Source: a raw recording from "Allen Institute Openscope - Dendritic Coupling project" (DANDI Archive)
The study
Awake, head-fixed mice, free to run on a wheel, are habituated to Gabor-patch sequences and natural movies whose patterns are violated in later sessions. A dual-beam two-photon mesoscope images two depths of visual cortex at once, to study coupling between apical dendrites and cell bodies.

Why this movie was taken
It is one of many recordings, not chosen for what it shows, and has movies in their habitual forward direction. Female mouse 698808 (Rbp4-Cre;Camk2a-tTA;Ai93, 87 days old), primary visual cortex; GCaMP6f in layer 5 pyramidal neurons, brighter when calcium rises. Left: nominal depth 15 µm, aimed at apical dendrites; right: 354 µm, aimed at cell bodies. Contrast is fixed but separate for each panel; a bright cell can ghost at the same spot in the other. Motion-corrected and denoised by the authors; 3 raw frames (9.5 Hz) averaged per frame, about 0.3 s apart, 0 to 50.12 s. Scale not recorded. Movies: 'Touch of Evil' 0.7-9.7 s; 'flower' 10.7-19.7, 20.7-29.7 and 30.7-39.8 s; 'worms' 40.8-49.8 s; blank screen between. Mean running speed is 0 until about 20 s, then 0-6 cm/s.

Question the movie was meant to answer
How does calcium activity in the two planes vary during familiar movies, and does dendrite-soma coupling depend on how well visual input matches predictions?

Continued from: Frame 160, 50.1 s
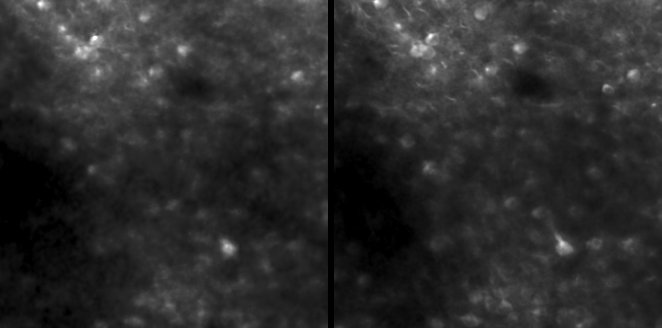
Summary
Layer 5 pyramidal neurons combine local and feedforward input near the soma with feedback reaching the apical tuft. Spikes admit calcium, which GCaMP6f reports. Throughout this movie, small, shifting sets of neurons fire in brief bursts while most of the labelled population stays dim, and an isolated flare usually loses half its signal in 0.4-0.9 s. No film evokes a sustained, field-wide response. During *Touch of Evil*, separate neurons flare at 5.4-6.3 and 8.8 s, and others around offset at 9.8-10.4 s; an isolated soma and one above the large dark region then fire together again at 13.2 s, in a different film. During *flower*, staggered firing (18.0 s) sometimes gathers into wider bouts, at 19.2-19.9, 31.2, 37.8 and 39.7-40.0 s. The bright cluster bursts neuron by neuron from 22.7 s, its cytoplasm still bright at 26.2 s. *Worms* brings selective bouts at 42.2, 44.1 and 46.3 s, and a tapering neuron flares around its end (50.1 s). Activity also occurs in blanks and while the mouse is still, so neither film nor running is required for firing.

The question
Partly for somatic activity; not at all for coupling. The deep plane shows sparse, staggered calcium rises during familiar movies. Repeats of *flower* match weakly: activity patterns of the first and second, and of the second and third, correlate at about 0.05, slightly above time-shifted pairings, and the first and third not at all. In the same mouse 20 days later, *worms* repeats match better (0.13-0.23). The superficial plane is almost wholly a copy of the deep one: its fine structure correlates with it at 0.97, flares coincide at about 4% of their deep size, and it lacks the vessels and branching dendrites that nominally similar depths show in later sessions (correlation below 0.2). It therefore probably holds little or no layer 1 signal, and crosstalk removal alone may not recover one. No movie here violates its usual order, so dependence on prediction is untested. In other work on V1 layer 5 neurons, tuft transients were about 60% as frequent as somatic ones, and neither visual stimulation nor locomotion altered coupling [PMC6974354]. Sessions with a true layer 1 plane, with and without violations, are needed.

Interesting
1. Three adjoining cluster neurons are not a fixed unit. One bursts without the others at 19.5, 27.4 and 44.1 s; the other two burst together at 23.0 s, and the first joins at 24.6 s. Confidence in the membership is fairly high; in its cause, low. Neuropil-corrected traces over many repeats, then paired recordings, would test this.

2. Three lower-field neurons fire together only around two film endings (40.0, 50.1 s); one of them also fires at 19.9 and 42.2 s. Across the field, activity in the last 2 s of films and the first second after is nearly twice that earlier in films, so it begins before offset. Confidence in a link to endings is low: five films, and no such rise in the same mouse 20 days later. Varying movie length while tracking pupil and running would separate anticipation, film content and arousal.

3. Thin processes flare without a visible active soma (26.2 s), while elsewhere soma and process light up together (37.8, 50.1 s). These could be dendrites of out-of-plane cells that fired, or local dendritic events. I am confident of the flares, but not that they are local. Volumetric imaging of sparsely labelled cells, tracing each process to its soma, would decide.

